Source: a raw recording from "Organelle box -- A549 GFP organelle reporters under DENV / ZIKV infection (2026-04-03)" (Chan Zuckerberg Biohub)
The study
Live A549 human lung adenocarcinoma cells, each well carrying one GFP-tagged organelle marker, were imaged in 3D every 6 h on a spinning-disk confocal, in two uninfected wells, a Dengue-virus well and a Zika-virus well. The collection lets organelle and cell appearance be compared between conditions.

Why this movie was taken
It is one of nine NCLN fields from the Zika-virus well (D2); it was not chosen for what it shows and may be uneventful. Left panel: GFP-tagged NCLN, an endoplasmic reticulum marker, as a maximum projection that may not span the whole cell depth, shown with gamma 0.7; the brightest parts can saturate. Right panel: the same field in label-free phase, one plane, reconstructed from brightfield. Scale 0.352 µm per pixel. Four frames, at 0, 6, 12 and 18 h after the first; filming began a few hours after virus was added (exact delay and dose not given). No channel reports which cells are infected. Cells can move, divide or detach unseen between frames. Bleaching, drift and focus are uncorrected. Fields of one well may overlap and are not independent replicates.

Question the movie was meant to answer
Do the ER reporter's distribution or brightness, or the cells' shape and number, change over 18 h in the Zika-virus well, and how does this compare with the uninfected and Dengue-virus wells?

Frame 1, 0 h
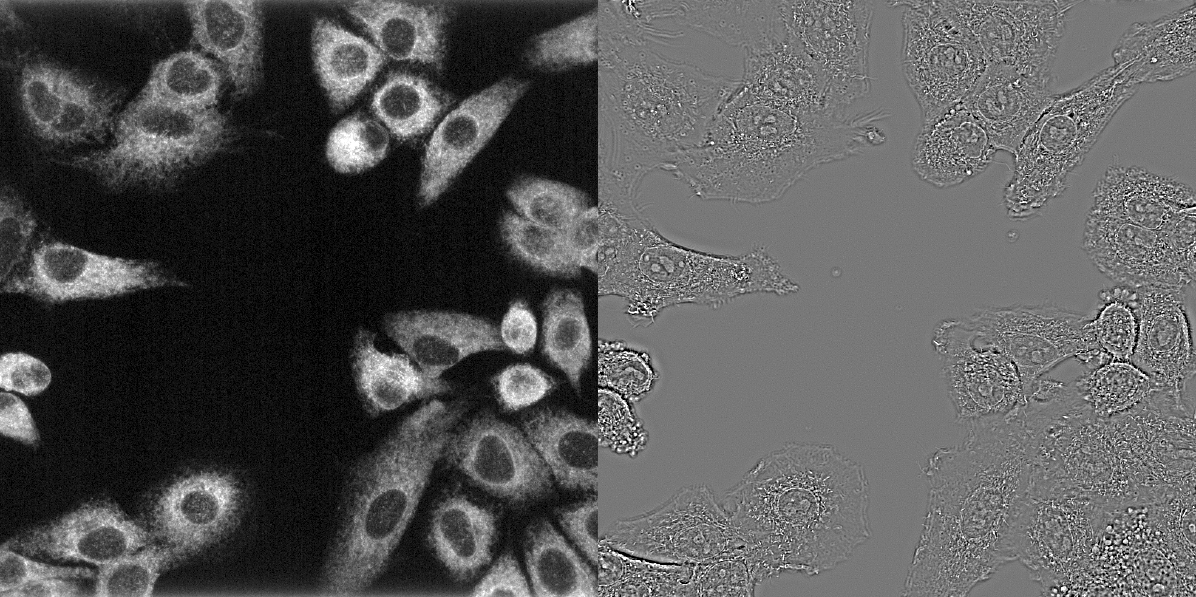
These A549 lung epithelial cells carry GFP on NCLN (nicalin), an ER membrane protein that in other work belongs to a translocon-associated complex helping ribosomes insert multi-spanning membrane proteins. The reporter therefore marks the membrane system that makes secreted and membrane proteins and is continuous with the nuclear envelope. Zika virus depends on this system: in other cells its polyprotein is made at the ER, its RNA is copied in invaginations of ER membrane, and new virions bud into the lumen, often as the ER gathers beside the nucleus. The movie asks whether such remodelling, or cell rounding and loss, appears here over 18 h.

At this point, a few hours after virus was added, most cells look healthy. They are spread and attached in a subconfluent layer, with thin lamellae in phase, and their ER rims a dark nucleus, is densest around it and thins into a fine network toward the edge. A few compact, rounded cells are brighter, probably because their ER is stacked in a thicker body; they could be dividing, loosely attached or stressed. One has its ER massed to one side of an off-centre nucleus, which could be early remodelling or just its rounded shape. Nothing here identifies infected cells.

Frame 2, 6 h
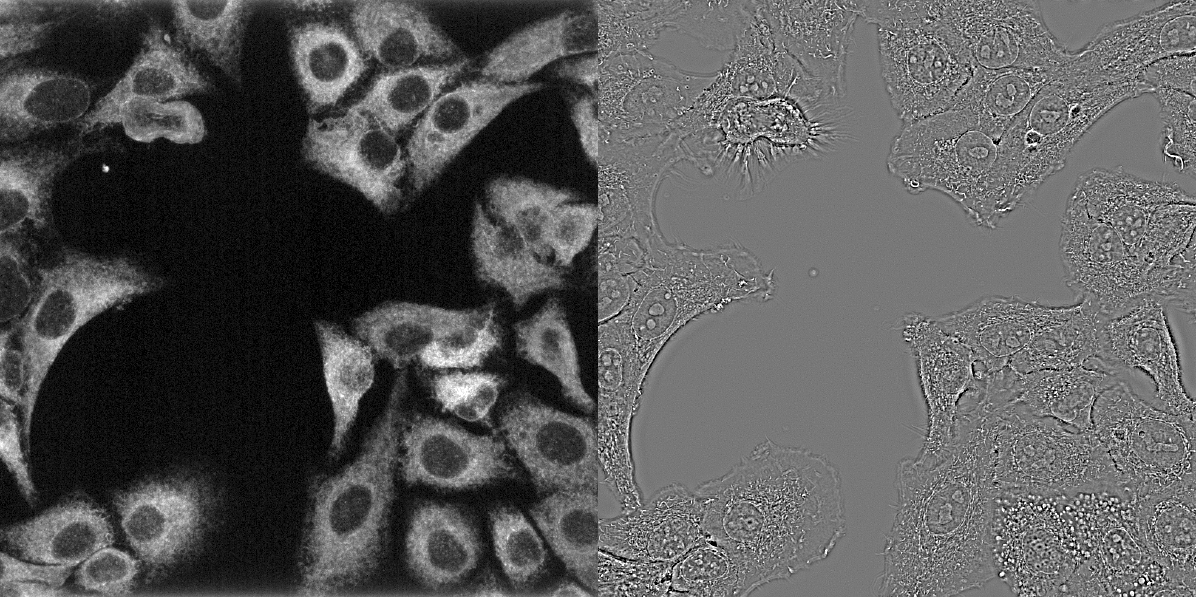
Over these 6 h the cells mainly spread and kept cycling, with no field-wide ER collapse or wave of rounding; the area they cover rose from about 41% to 48% of the field. The rounded cell with one-sided ER has flattened against its neighbours and its ER now surrounds the nucleus, so its earlier asymmetry was more likely shape than viral remodelling. The small bright cells in the lower cluster have probably become the two flatter, still bright ones there, and flatter cells also occupy the left edge where a compact pair sat. They could have been recently divided daughters re-attaching, though no division was caught.

One cell in the upper left group is rounded, anchored by radiating retraction fibres, with ER pushed into a rim around a dark bar. This fits mitosis, when the ER is excluded from chromosomes and spindle.

In the right-hand group, the spindle-shaped cell has two new ER-poor pockets, one toward each end of its nucleus, each matching a refractile body in phase, perhaps vacuoles or engulfed debris. A droplet-filled cell in the lower cluster was already so at 0 h. Neither identifies infection.

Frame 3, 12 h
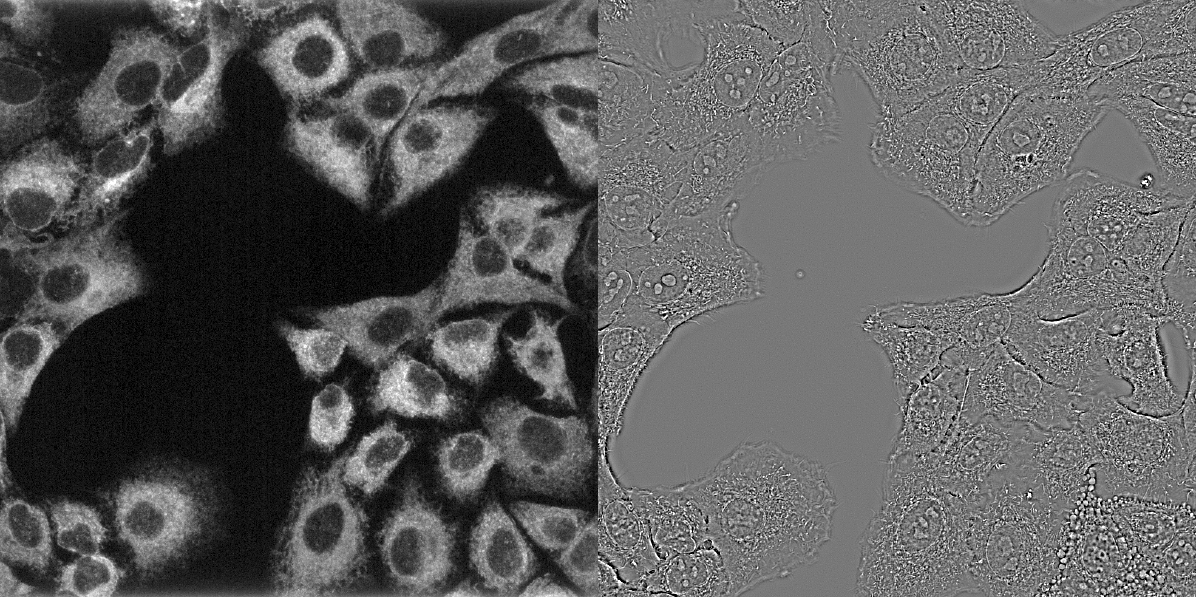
The culture is still growing and spreading, now covering about 55% of the field, without field-wide ER collapse. The rounded cell in the upper left group is gone and flat cells with intact interphase nuclei occupy its place, so it probably finished mitosis and its daughters re-attached, though they cannot be matched with certainty. The lower cluster now holds more small, compact cells. Two pairs lie where single cells were, suggesting further divisions between frames, but migration could contribute.

Epithelial contacts are also strengthening: the lower-left cell of the trio at the right edge has elongated into a bridge to the top of the lower cluster. Just below it, a cell has become spiky with concave edges, a retraction that could reflect crowding, tension or stress.

The main ER change is in the upper left group, where two neighbouring cells carry dense NCLN-marked ER along one side of the nucleus, about 2.5 times as bright as the typical ER in this field. Both lie flat in phase, so rounding does not explain it; viral remodelling could, and so could ER reorganisation as daughters re-spread after mitosis. A compact cell in the lower cluster is also one-sided, but was already bright and compact. The spindle-shaped cell's pockets are fainter, yet a refractile body still sits beside its nucleus, so the inclusion persists.

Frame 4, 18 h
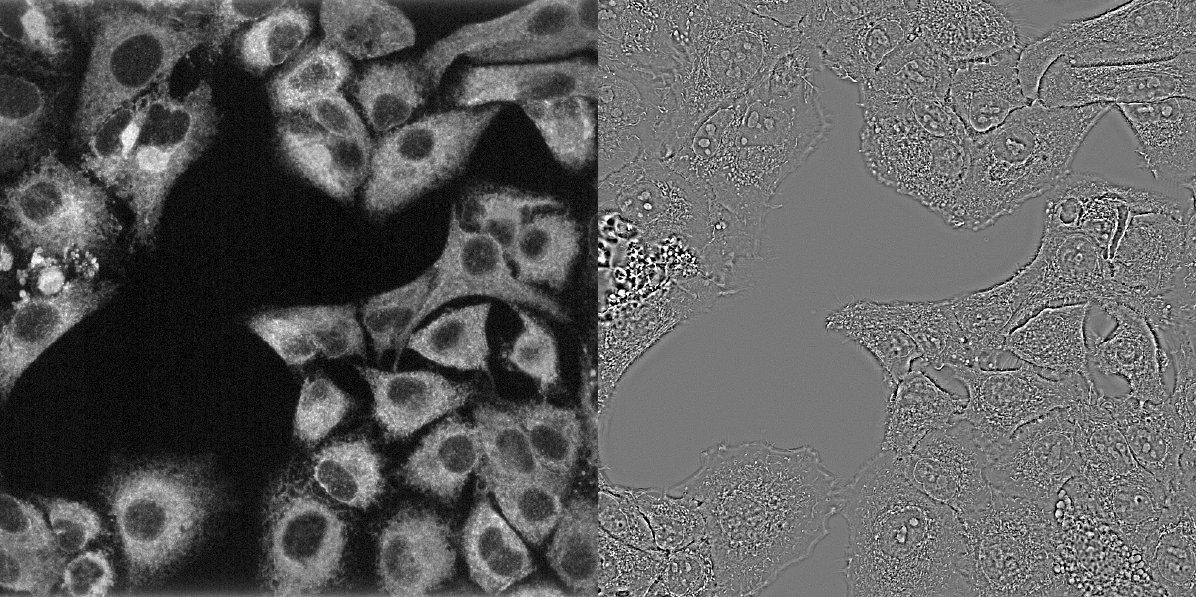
Two changes stand out at 18 h: one cell has broken down, and ER has gathered into compact bodies in a few others. In the upper left group, dense, sharply bounded NCLN-rich masses of roughly 50 and 100 µm² in projection press against two neighbouring, deformed nuclei. They are about 2.5 to 3 times as bright as the typical ER, little more than the one-sided ER at 12 h, so that ER has probably compacted rather than brightened, although cell movement prevents certain matching. Phase shows no border between the two nuclei, so they could belong to two overlapping cells or one binucleate cell. The area is flat, making simple rounding a weaker explanation. A third such body lies in a cell cut by the corner of the field, and a broader one in the right-hand group. In other A549 work, Zika replication vesicles cluster on one side of the nucleus (PMC13288479), which these resemble, but stacked or aggregated tagged protein could look similar.

Below the upper left pair, bright NCLN-bearing globules coincide with refractile blebs in phase, fitting apoptotic-type fragmentation, possibly virus-induced; which cell died is unclear.

Elsewhere the culture keeps its nuclear-rimming ER. The large cell at the bottom has met the lower cluster. The spiky cell there has fewer spikes but is smaller, its ER-bearing body down about a quarter since 12 h, so its retraction continued. These local changes could reflect infection, but nothing here identifies infected cells.

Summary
NCLN-GFP marks the ER, which makes membrane proteins, encloses the nucleus and, in other work, houses Zika replication. At 0 h, most A549 cells were spread with nuclear-rimming ER thinning toward their edges, while a few compact cells were brighter. By 6 h, one cell had rounded on retraction fibres and cleared its ER from a central bar, fitting mitosis. By 12 h, flat interphase cells occupied its place and the lower cluster held more small cells, so the culture probably kept dividing while neighbours spread and rejoined. At 12 h, two flat neighbours in the upper left group, besides one compact cell in the lower cluster, had one-sided ER. By 18 h, that group contained dense NCLN-rich masses against two deformed nuclei, in two overlapping cells or one binucleate cell; a third body lay in a cell at the field's corner and a broader one in the right-hand group. Below the pair, bright globules and refractile blebs marked a dying cell. Most other cells kept ordinary ER. Infection could explain the local changes, but nothing shows it.

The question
This movie answers partly. ER distribution changed locally, from one-sided ER at 12 h to compact juxtanuclear masses at 18 h, without field-wide collapse. Median brightness within cells stayed level over 18 h; bleaching, focus and saturation prevent firm claims. Cell cover rose from about 41% to 58% of the field and visible nuclei from roughly 35 to 45, through probable division and possibly migration, despite one apparent death. Shape changes were mostly spreading and division-like rounding, with one cell still shrinking at 18 h.

One field from each uninfected well, two more Zika fields and one Dengue field give a limited comparison. Median brightness fell about 13 to 20% in all five, infected or not, and cover rose in all five, so neither sets Zika apart. Compact, sharply bounded ER masses and fragmenting cells also appeared in the other Zika fields and the Dengue field. No comparable fragmentation was seen at 18 h in the two uninfected fields, but one held several flat cells with dense one-sided ER beside deformed nuclei. One-sided ER is therefore not specific to virus; the compact masses and deaths fit infection better, but with so few fields and no infection marker no change can be assigned to Zika.

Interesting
1. The masses against two nuclei at 18 h lie near the 6 h mitotic cell. They could be clustered viral replication vesicles, which occupy one side of the nucleus in most Zika-infected A549 cells by 24 h in other work (PMC13288479), stacked tagged ER, or a feature of daughters or a binucleate cell. The probable predecessors at 12 h were separate, which weakens failed cytokinesis if they are the same cells. Confidence is high in the masses, low in their cause. Staining for double-stranded RNA, Zika envelope and a second ER marker, with lineage tracking and uninfected controls, would separate these.

2. From 6 h, the left group kept a smooth edge, mostly concave, along the cell-free gap. In other epithelia, concave edges favour contractile actin bundles and gather ER sheets (PMC12527913). Confidence is moderate; actin and myosin imaging plus laser cutting would test it.

3. A droplet-filled cell appears in the lower cluster at every time, with fewer obvious droplets at 18 h, if it is the same cell. It could store and later use lipid, or be vacuolated. Its presence at 0 h argues against a late viral effect. Confidence is low; lipid dye and faster tracking would help.

